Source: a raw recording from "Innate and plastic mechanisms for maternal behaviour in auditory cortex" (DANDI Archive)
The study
Isolated mouse pups emit ultrasonic distress calls, and virgin females can learn to retrieve them while co-housed with a mother and litter. The authors imaged calcium in excitatory or inhibitory neurons of female auditory cortex during pure tones, recorded pup calls and calls morphed in tempo. They ask how much call sensitivity is innate and how pup experience and oxytocin shape it.

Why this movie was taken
It is one of many recordings made to compare responses across sounds, cell types and animals; it was not chosen for its content and may be uneventful. It shows the right auditory cortex of mouse EV86 (C57BL/6), a co-housed virgin, by in vivo two-photon imaging. Excitatory neurons carry a calcium indicator (type not recorded) and brighten as calcium rises with firing. Pup calls with changed inter-syllable intervals were played, but sound times are not stored. There is one grey panel, 0.256 s per frame, 0 to 59.14 s, excerpted from raw frames 1105-1338 of 2020. A 3-frame running mean (0.8 s) and 0.9 px smoothing blur brief events; contrast is fixed. Motion and bleaching are uncorrected. Scale is unknown; the picture may be rotated or mirrored.

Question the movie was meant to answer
Which cells, if any, change brightness during a session of tempo-morphed pup calls, when, and how do they differ from one another?

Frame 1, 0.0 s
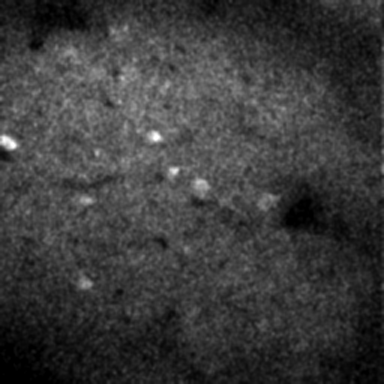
Excitatory neurons of the auditory cortex sit here in a dense mesh of dendrites and axons, the neuropil. Sound-driven input from thalamus and other cortical cells makes them spike. Each spike opens voltage-gated calcium channels, and the indicator brightens within a fraction of a second, then fades more slowly as calcium is pumped out. In other work on mouse auditory cortex, excitatory firing is sparse: inhibition keeps most cells quiet to any one sound, and responses vary between trials. The experiment asks whether this co-housed virgin's neurons respond to pup calls when the gaps between syllables change.

At this moment about seven compact bodies, probably somata, stand out from the neuropil, two of them much brighter than the rest: one at the tissue edge of the field and one near the centre. They may be firing, but a single frame cannot separate activity from high indicator expression or a damaged, calcium-loaded cell. Most other somata barely rise above the diffuse neuropil signal, which suggests low resting calcium, weak labelling or a position out of focus. Unlabelled gaps, including a broad one beside a faint cell and thin branching ones, are probably blood vessels, which exclude the indicator and serve as landmarks for tissue motion.

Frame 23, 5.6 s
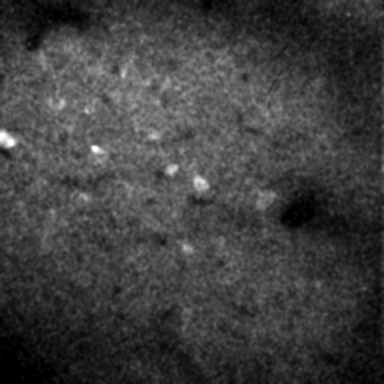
Excitatory neurons here fire in brief bouts, some of them clustered in time. The bright cell near the centre was probably caught just after spiking: its indicator signal halves within about 1 s and is low by 2 s, as expected when calcium is pumped out and few new spikes arrive. This answers the earlier doubt for that cell. The lower soma also fades, over 3 to 5 s. The edge cell stays bright throughout, so high expression or chronically high calcium explains it better than a single burst.

Around 4.6 s a previously invisible soma lights up as a ring, probably because its nucleus excludes the indicator, and has largely faded by 5.6 s. By then a small body left of centre, one of the central somata and a cell below it have brightened. The surrounding neuropil also brightens a little across the whole field from about 4 s, so these cells may share an input. Pup calls could have driven it, but spontaneous or arousal-linked firing is equally possible without sound times. The tissue slides sideways between 4 and 5.6 s, so a change of focus may contribute.

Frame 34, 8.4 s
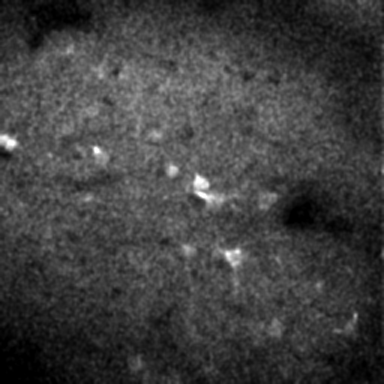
Excitatory neurons now rise on top of a shared increase in activity. The neuropil brightens across the whole field to a peak near 6.3 s, about 12% above its level at 3 s, which suggests a common input to many axons and dendrites; in mouse visual cortex neuropil signals are likewise coherent over at least 200 µm [PMC5519560]. The small cell left of centre peaks with it at 6.4 to 6.7 s and then declines. The cell near the centre that was brightest at 0 s rises again more weakly at about 7 s, and the larger central soma climbs until about 8 s.

A second, smaller neuropil rise near 8.4 s is strongest in the lower tissue, where the triangular soma goes from faint at 7.9 s to bright at 8.4 s with thin processes on two sides. This shape fits a pyramidal cell, in which spikes travelling back into dendrites probably open calcium channels there too. A curved process near the far lower edge brightens with it. The elongated body under the larger central soma appears by 6.1 s, holds and then steps up at 8.4 s, as if spiking in two bouts. Small vessel-like gaps keep their pattern, so focus is a weak explanation. Whether calls drove either wave cannot be told without sound times.

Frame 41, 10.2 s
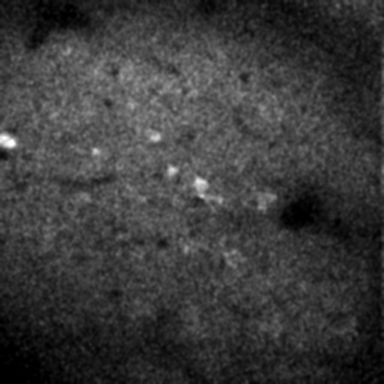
The excitatory neurons that had just brightened now lose signal, as expected if spiking stops and pumps and exchangers clear calcium from the cytoplasm. The triangular, probably pyramidal cell stays bright to about 8.7 s, then falls to a faint outline by 9.7 s, and its lower process disappears with it. The elongated body and the cell left of centre fade more gradually, and the curved process is nearly gone by 9.7 s. The larger central soma dims but remains bright.

The neuropil across the whole field dims over the same period, back to its level before the two waves, so the cells' shared fade looks like the end of a common bout of activity. The small vessel-like gaps hold their pattern and the tissue barely slides, which argues against a change of depth. Against this trend, the cell near the centre that was brightest at 0 s becomes brighter and more compact again by 10 s. It is probably firing a few more spikes while its neighbours quieten.

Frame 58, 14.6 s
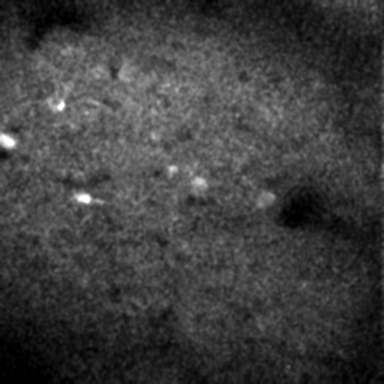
One excitatory neuron now fires strongly while its neighbours quieten. A soma just below the vessel-like gap left of centre is only a faint patch through 12.3 s, then by 13.1 s is among the brightest cells, with processes lit on two sides. The cell was already in view and the central somata did not brighten with it, so a spike burst explains this better than focus. Its soma stays bright to 14.6 s while its processes dim and appear to shorten, probably because thin dendrites, with more membrane per volume, clear calcium faster.

By 14.6 s a second cell, above the edge cell, shows a compact bright spot on a fainter body, with fine curved processes nearby that may or may not belong to it. The 1 to 1.5 s lag argues against one synchronous response here, though call-driven firing remains possible.

The elongated body is nearly lost by 11.8 s, and the cell near the centre that had been brightest at 0 s fades between about 11 and 13 s, both compatible with calcium clearance. The lower soma that had faded early on brightens modestly at 11.5 to 12.3 s and fades again, another small, separate event.

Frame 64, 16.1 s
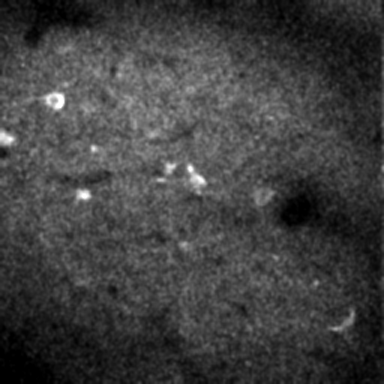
The excitatory neuron above the edge cell probably keeps firing: over about 1 s its compact spot grows into a full bright soma. By 15.6 to 15.9 s it shows a ring around a darker centre, as expected if calcium-bound indicator fills the cytoplasm but is largely excluded from the nucleus. The earlier spot was therefore probably one side of this soma.

The imaged depth also seems to change. The cell's leftward process fades near 15.4 s and returns by 15.6 s, while its upper processes weaken. The central somata become angular, with a short process beside them, the faint cell by the broad gap turns more ring-like, and vessel-like gaps change shape. Tissue movement thus probably adds to any calcium rise, including the curved lower process reappearing at 15.9 s.

The cell below the vessel-like gap keeps a bright soma but loses its process by 15.4 s. Faster dendritic clearance, which I proposed earlier, is now less certain, because the process may simply have left focus.

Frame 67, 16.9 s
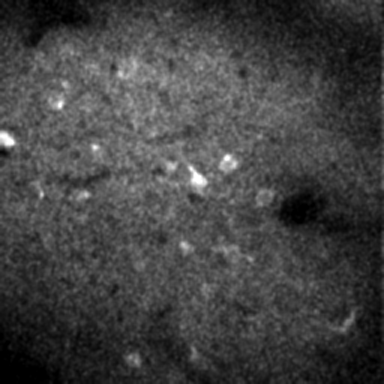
The tissue probably moves here, so the imaged plane cuts different parts of the excitatory neurons, and only some of the brightening need be firing. The soma above the edge cell is still a clear ring at 16.4 s but is mostly one off-centre spot by 16.6 s, whereas calcium clearance would be expected to dim the whole ring. Its earlier growth from spot to ring may therefore also have been partly movement, so I trust my "keeps firing" reading less. The cell below the vessel-like gap dims over the same interval, while two small bodies near the lower edge and a short process on the left emerge.

The best candidate for firing is a soma beside the bright central cell: a faint ring at 16.4 s, it is bright by 16.9 s, strongest at its upper margin. Its neighbour by the broad gap barely changes, which favours a calcium rise. The small cell left of centre, which peaked near 6.5 s, also lights up again around 16.6 s. The shared timing leaves focus possible, but a common input to these cells would look the same.

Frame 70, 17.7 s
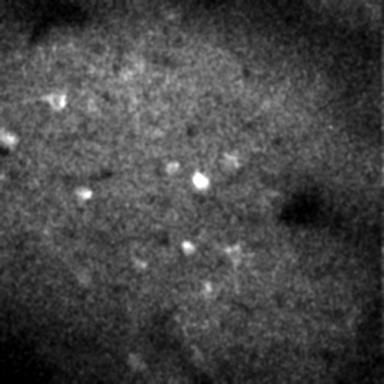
Excitatory neurons and the neuropil around them brighten together while the brain moves. The neuropil reaches its highest level so far at about 17.4 s, some 14% above 14.3 s and most strongly in the lower tissue, and the rise spans the whole field. The bright central cell, the small soma below the central group and the cell below the vessel-like gap brighten with it, and the triangular, probably pyramidal cell emerges with a downward process. A shared input is therefore likely, although none of it can be credited to pup calls.

The tissue slides sideways fastest at the same time, and some shape changes fit a new cutting plane: the central cell loses its tapering process and becomes rounder, the cell by the broad gap almost vanishes, the curved lower process disappears and the edge cell dims. In other work, brief body twitches in mice are accompanied by altered firing in a subset of auditory cortical excitatory neurons [PMC13326863], so one such movement could explain both the shift and the activity, but the animal is not seen here.

The soma beside the central cell loses about 40% of its signal within 0.8 s. That is compatible with calcium clearance after a short burst, so firing there remains plausible.

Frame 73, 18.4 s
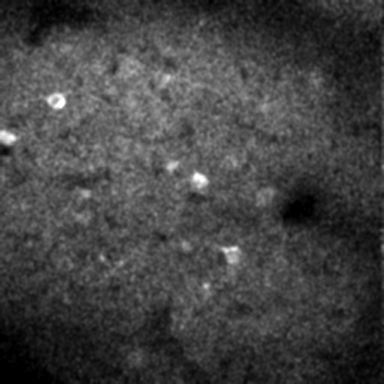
The shared rise now subsides, and the excitatory neurons follow it with different delays. The cell below the vessel-like gap and the small soma below the central group, which had brightened together, fade together to faint patches within 0.8 s as the neuropil dims. The soma beside the central cell continues its smooth decline. Fading this fast was also seen in the ring-shaped soma near 4.6 s, so calcium clearance after a short burst is possible. The brain is still sliding, the gap under the central cell darkens and the cell by the broad gap re-emerges as a faint disc, so a change of cutting plane may add to it.

The triangular cell changes the other way: by 18.2 s its soma is well outlined, brightest along its upper margin, while its downward process is lost. A calcium rise may contribute, but firing alone would not be expected to remove the process. The soma above the edge cell likewise closes into a complete ring around its dark, probably nuclear centre as its leftward process fades, consistent with a cut nearer mid-soma. The common fall of neuropil and several cells is the tail of a field-wide event whose trigger is unknown.

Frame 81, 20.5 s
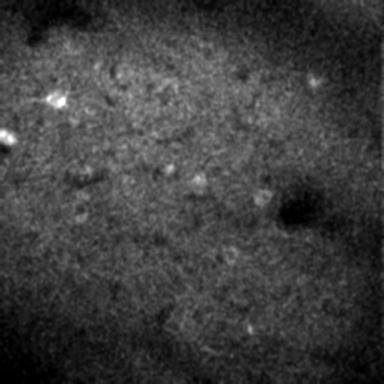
The central excitatory neuron now probably clears calcium after spiking: its soma dims steadily from 18.4 to 20.5 s, close to the roughly 2 s decay seen earlier, while its small neighbour and the edge cell change little. This is better evidence for reduced firing than the abrupt changes before it, though drift may contribute.

The soma above the edge cell goes the other way at first. Its ring fills to a nearly solid bright body by 19.2 s and holds to 19.7 s, so either calcium rises or the plane leaves the nucleus for cytoplasm. It then drops by 20.2 s, just as the triangular cell, already fading for over a second, shrinks to a faint ring and a ring-shaped soma below the edge cell, seen only at 19.5 to 19.7 s, disappears. The tissue jumps sideways at 19.7 s and the cell by the broad gap sharpens into a ring, pointing to another shift of the cutting plane.

A small body near the far upper margin brightens gradually from about 18.5 s through 20.5 s. Its smooth climb across these jumps suggests a separate, sustained calcium rise.

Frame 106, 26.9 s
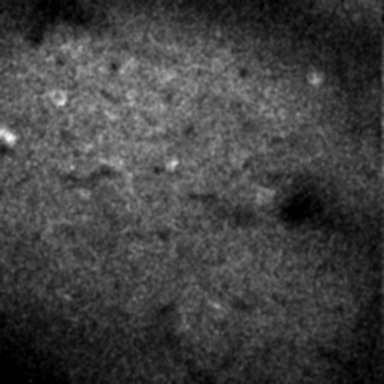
The excitatory neuron above the edge cell probably has another calcium rise and then quietens. Its soma fills to near saturation by 22.5 s, with its leftward process lit, and falls back by 23.6 s to a ring that holds to 25.9 s. By 26.9 s the whole ring has dimmed while keeping its outline, which fits clearance after spiking. The soma near the far upper margin stays lit throughout and is brightest near 23.8 s.

The imaged plane departs furthest from its usual depth here: small vessel-like gaps lose about a fifth of their contrast between 21 and 24 s, then largely recover. A curved, branching process near the upper margin appears by 21.5 s, is strongest at 22.5 s and is lost by 24.8 s, so it may be an axon or dendrite that the shift brought into view, active or not.

The bright central soma is lost by 21.5 s, and the triangular cell and the small soma below the central group vanish too. The shift could hide them at first. They remain dark at 25 to 26.9 s, when the gaps have mostly returned, so reduced firing probably contributes as well.

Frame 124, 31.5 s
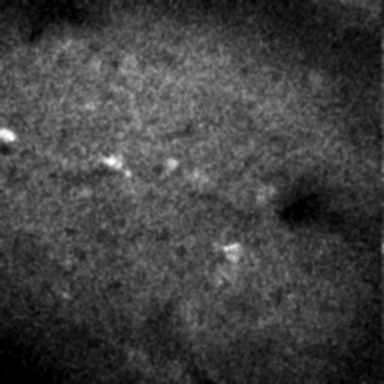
A neuron along the upper margin of the vessel-like gap left of centre switches on early in this interval, followed by the triangular, probably pyramidal neuron below the central group. The first cell rises from about 27 s, brightens with an adjoining bead by 29.2 s, dips at 30.0 s and is strongest at 31.5 s, which suggests two overlapping spike bouts. The triangular cell is absent at 30.0 s, a small spot at 30.7 s and a bright, angular soma by 31.5 s, with a fainter patch below that may be a dendrite. It is the cell active near 8.4 and 18.4 s. The lower neuropil brightens with it more than the upper, as it did near 8.4 s, so a local input may recruit both.

The soma near the far upper margin fades overall through the interval, and the ring above the edge cell is gone by 28.4 s; both fit calcium clearance. The larger central soma stays dark until a faint patch returns by 31.5 s. Small vessel-like gaps are close to their usual contrast by 30 s, so by then its darkness more likely means low firing than lost focus. The small central soma stays fairly steady.

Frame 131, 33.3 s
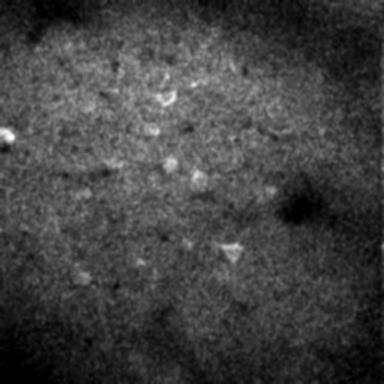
Several excitatory neurons brighten almost together near 33 s, probably through a shared calcium rise. By 33.3 s a crescent-shaped soma margin with thin processes stands out above the central group, probably cytoplasm beside an indicator-poor nucleus. The small body below it lies where the brightest central cell was at 0 s, so that neuron is active again. The soma near the lower left margin also begins to appear, and the neuropil around them brightens. Small vessel-like gaps stand out slightly more, so a little refocusing may contribute, but their pattern is unchanged and the tissue hardly slides.

The larger central soma, dark since 21.5 s and only a faint patch at 31.5 s, brightens from 32.8 to 33.3 s, so its absence was not permanent.

The neuron along the vessel-like gap loses more than half its signal from 31.7 to 33.0 s, its bead first, consistent with calcium clearance after spiking. The triangular cell dims slightly by 32.3 s and returns as a crisp outline without its lower patch, so its bout continues or renews, with a small change of focus possible.

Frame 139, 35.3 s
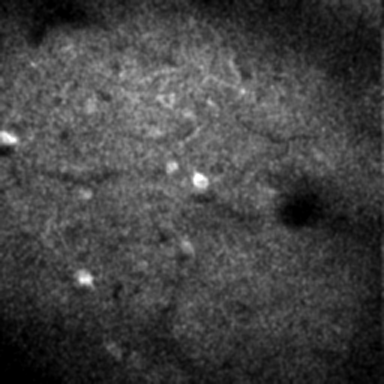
Several excitatory neurons fire together, then the larger central soma follows, while the neuropil rises across the whole field. The crescent-shaped cell, the early bright central cell below it and the soma near the lower left margin surge at once. The first two peak near 33.8 s, when the crescent closes into a ring as expected for cytoplasm around a nucleus, then lose half their signal within about 0.5 to 0.8 s, compatible with calcium clearance after short bursts. The lower-left soma instead stays bright to 35.3 s, with a thin process lit toward the upper left at 33.5 to 34.3 s, which suggests continued firing.

The larger central soma climbs mostly from 34.3 to 35.1 s into a bright body. Its small neighbour stays fairly steady. The neuropil peaks near 33.5 s and again at 35.1 s, most strongly in the upper tissue, where fine branches emerge near the margin. Two successive waves of shared input would explain both groups. The triangular cell fades meanwhile and is lost by 35.1 s. The tissue slides slowly but its vessel-like gaps keep their pattern, so depth change is at most a minor contributor. Whether calls drove either wave is unknown.

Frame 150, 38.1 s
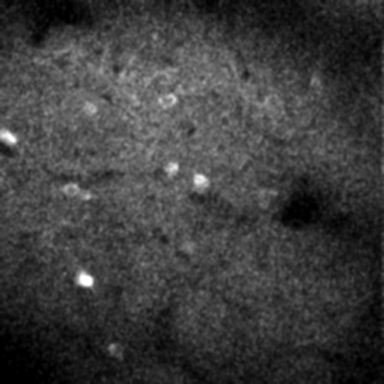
The excitatory neuron near the lower left margin keeps firing: its soma grows brighter and more solid through 38.1 s, and a cell merely clearing calcium slowly would not rise. A thin process below it shows at 37.1 to 37.6 s, then is lost while the soma holds, so that brief view may reflect faster clearance in a thin process or a small change of focus. The larger central soma stays near its peak to about 37.6 s and dims modestly by 38.1 s, consistent with calcium clearance, while its small neighbour changes little.

Two curved processes near the upper margin strengthen from 35.8 s, hold to about 37.1 s and are nearly gone by 38.1 s. They may be dendrites or axons. The ring-shaped cell above the central group has a second, weaker rise around 36.9 to 37.4 s, then weakens. The neuropil dims across the field over the same interval, so these upper structures may share the end of one bout of input. A new ring-shaped soma appears between 37.6 and 38.1 s just below the vessel-like gap. The gaps themselves keep their contrast, so a separate calcium rise explains it better than a change of depth.

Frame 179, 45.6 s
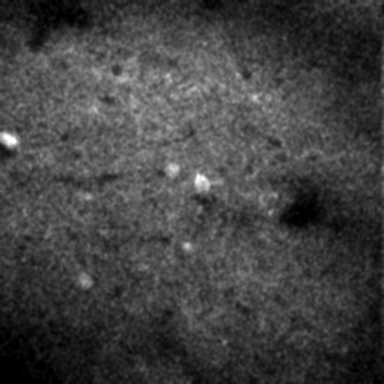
The excitatory neuron near the lower left margin probably fires for a few more seconds, then quietens. At 40.7 s its soma is largest and brightest, and a long, thin, beaded process, probably a dendrite or axon, is lit toward the upper left. The process is gone by 42.0 s, but the soma stays near its peak until about then; it loses half its signal by 44.5 s and is a faint disc by 45.6 s. This slow decline suggests dwindling spikes with calcium clearance. The edge cell and the small central soma change much less, so focus alone is unlikely. The ring below the left gap has its own course, brightening at about 40 and 43 s before it is lost by 44.5 s. The ring-shaped cell above the central group and the curved upper processes, still visible at 40.7 s, have mostly faded by 42.0 s.

At the end, activity rises across the field. The neuropil brightens by about 16% from 43 s to a peak at 45.6 s throughout the tissue, and the larger central soma, dim from 39.4 to 44.3 s, brightens with it, as does a small body below the central group. Vessel-like gaps keep their pattern and the tissue slides little, so a shared input is more likely than a change of depth. Its trigger, call or internal state, is unknown.

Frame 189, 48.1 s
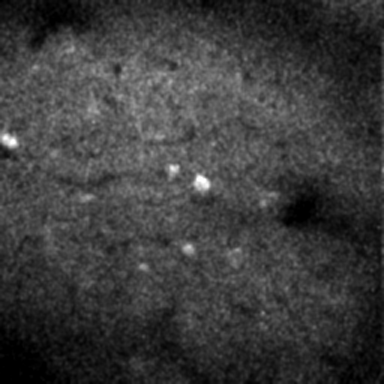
The larger central excitatory neuron probably keeps firing: its soma fills out between 45.6 and 46.3 s and stays near its brightest through 48.1 s, longer than one burst followed by the roughly 2 s fade would allow. Its short side process is lost by 46.1 s as the soma brightens, so focus or faster clearance in a thin process may explain that loss. The small body below the central group stays bright with it. The neuron near the lower left margin finishes its long decline, holding as a faint disc to 46.3 s and almost merging with the neuropil by 48.1 s, as expected once spiking stops.

The field-wide neuropil rise that peaked at 45.6 s subsides within about 1 to 2 s, so the central soma outlasts the shared event that it began with. The tissue hardly slides and vessel-like gaps hold their pattern, so little of this needs a change of depth. A faint angular outline, probably the triangular cell, emerges between 47.6 and 48.1 s, too weak to call firing. Fine processes above the broad gap show only near 46.1 to 46.3 s, as the neuropil rise fades.

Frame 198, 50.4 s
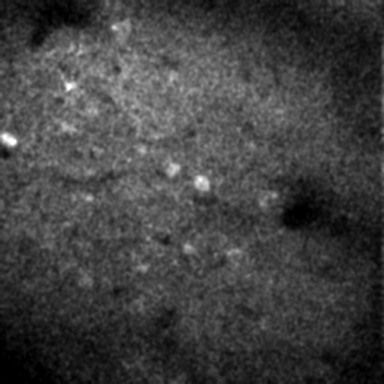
Several excitatory structures in the upper tissue brighten together on a field-wide rise in activity. Above the edge cell nothing stands out at 49.2 s, a faint spot shows at 49.7 s, and it brightens steadily through 50.4 s with a short process above it. It lies about one soma's width from the ring-shaped cell seen earlier there, so it is probably a different body, perhaps the one that flanked the ring near 15 s. A patch below it and a soma near the far upper margin emerge by 50.2 to 50.4 s.

The neuropil brightens throughout the field from about 49 s, by over 10% and most strongly in this upper region, so a shared input is the most economical reading. The triangular cell, which had faded by 49.2 s, also begins to return. The tissue slides by less than a soma's width, and small vessel-like gaps keep their pattern in most of the field; the fine texture changes briefly near these upper cells, so local refocusing may add to their rise. The larger central soma does not join: it loses some brightness from 48.4 to 49.2 s, which fits dwindling spikes and calcium clearance, and then holds.

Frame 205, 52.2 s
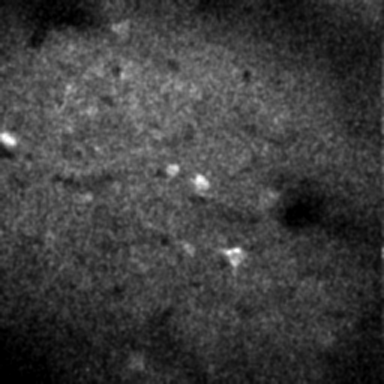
The triangular, probably pyramidal neuron below the central group is the best candidate for firing now. Only a faint upper margin shows at 50.4 s, but its soma brightens over about 1 s and stays bright to 52.2 s, with a short process toward the central group and a thin one below. This resembles its appearance near 8.4 s, so a repeated spike bout with calcium entering the dendrites is plausible. It starts as the field-wide neuropil rise peaks at 50.7 s and continues after the neuropil has dimmed again.

The cell body above the edge cell does the opposite: it holds to about 51.2 s, then fades almost to neuropil level by 52.2 s, and the patch below it fades later, after 51.7 s. The rise there was thus brief, and the pace fits calcium clearance at the end of the shared event. The soma near the far upper margin is still visible.

Small vessel-like gaps keep their pattern and the tissue hardly slides, so a change of depth is unlikely to explain the triangular cell. The larger central soma stays bright, so its earlier dimming did not continue. Cells recruited around one event therefore end their bouts at different times.

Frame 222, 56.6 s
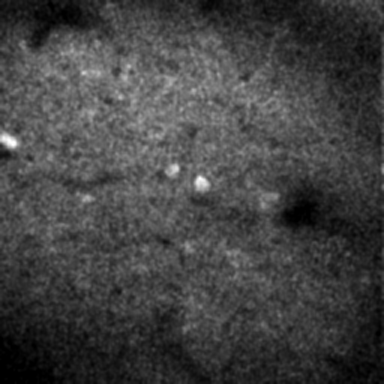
The triangular, probably pyramidal neuron most likely stops spiking and clears its calcium. Its soma is still bright at 53.0 s, drops sharply by 53.8 s as its thin processes are lost, lingers as a faint angular outline to 55.0 s and is almost neuropil by 55.8 s. This fall over about 2 to 3 s matches the fades seen earlier and supports the spike bout I proposed at 52.2 s. The soma near the far upper margin fades by 53.8 s too, so the two may be quieting together. The larger central soma dips at 53.8 s but is compact and bright again by 55.0 s and stays so, suggesting continued firing or persistently high calcium. Its small neighbour and the edge cell change little.

Then activity rises across the whole field. The neuropil brightens by about 15% between 53 and 56.6 s throughout the tissue, with fine processes emerging in its upper part, yet no soma in view brightens strongly with it. Vessel-like gaps keep their pattern and the tissue hardly slides, so this is better explained by input to many axons and dendrites that stays mostly below firing threshold here, or by activity of cells outside the plane. Without sound times its trigger is unknown.

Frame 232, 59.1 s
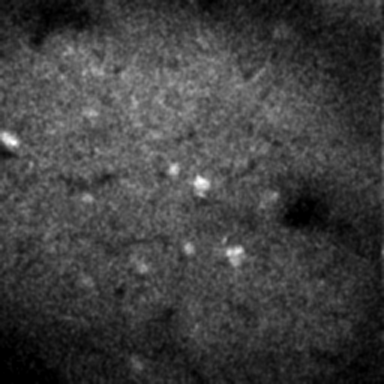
The triangular, probably pyramidal neuron below the central group starts another spike bout about 1 s after its signal had sunk to neuropil level. It begins as the field-wide neuropil rise peaks and falls back: a faint angular outline is visible by 56.8 to 57.1 s, changes little to 57.9 s, strengthens by 58.4 to 58.6 s and is a bright soma by 59.1 s, with a short process toward the central group. This stepwise climb suggests accumulating calcium.

From 57.9 s a small body beside that neuron and several faint bodies in the lower tissue emerge while the neuropil brightens again, so a second shared rise may be starting. The gaps and tissue position change little, so focus is a minor concern. The larger central soma stays bright, now with a small bead below it, and the edge cell changes little.

Across the recording, individual neurons rise and fall on their own schedules, but many rises begin within repeated field-wide neuropil waves. Without sound times, neither the cells nor the waves can be called call-responsive.

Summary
When excitatory neurons in auditory cortex spike, calcium enters and the indicator brightens; pumps and exchangers then clear it. Here activity has two layers. Single cells fire in bouts: the cell near the centre that is bright at 0 s halves within about 1 s and flares again near 7, 10 and 33.8 s; the triangular, probably pyramidal neuron brightens near 8.7, 18.4, 31.7 and 52.7 s and again by 59.1 s; the cell below the left vessel-like gap bursts at 13.1 s; the ring-shaped soma above the edge cell is bright from 14.6 to about 26 s. The lower-left neuron is bright from 33.5 s, holds to about 42 s and fades by 48 s. The larger central soma is bright near 8, 16 to 19, 34 to 38 and from 45.6 s, and dark from 21.5 to about 30.5 s. The edge cell changes little.

Beneath these, the neuropil brightens across the whole field, by roughly 10 to 16%, in waves peaking near 6.3, 17.4, 35.1, 45.6, 50.7 and 56.6 s. Many cell rises begin within these waves. Clear movement of the tissue falls between about 15 and 24 s, with the plane furthest from its usual depth at 21 to 24 s. At other times vessel-like gaps largely keep their pattern.

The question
Partly answered. Individual cells change at different times and for different durations. The best cases are the early central cell, the cell below the left gap (12.8 to 14.6 s), the lower-left neuron (33.3 to 48 s) and the triangular cell's bout (50.4 to 55.8 s). Changes between about 15 and 24 s are weaker evidence because cell shapes changed with movement. There is a field-wide component as well, so the cells are not wholly independent. Whether calls or their tempo drove any of this is not answered, because sound times are missing. In another recording of this same field made during pure tones (rec_15980633), the early central, larger central, lower-left and triangular cells also brighten and neuropil fluctuations of similar size occur, so neither is specific to pup calls.

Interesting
1. The neuropil waves may be a shared input, from sound or from a change in brain state. In mouse visual cortex neuropil signals are coherent over at least 200 µm [PMC5519560], and in mouse auditory cortex brief body twitches modulate a subset of excitatory neurons [PMC13326863]. I am fairly confident that the waves are real, but their cause is a guess. Sound onsets, body video and pupil tracking would separate the options.

2. The triangular neuron lights up at least five times, with processes near 8.4 and 52.2 s. It could fire in bouts with spikes invading its dendrites. I am moderately confident of the bouts at 8.7, 31.7 and 52.7 s, less of the one at 18.4 s because the tissue was moving. Aligning its trace to sound onsets, or targeted recording, would test this.

3. The edge cell stays very bright while others show dark, probably nuclear centres. It could be overexpressing indicator or be injured and calcium-loaded; confidence is low, since display saturation may hide changes. A calcium-insensitive co-label would help, and labelled vessels can serve to track depth [PMC7318612].

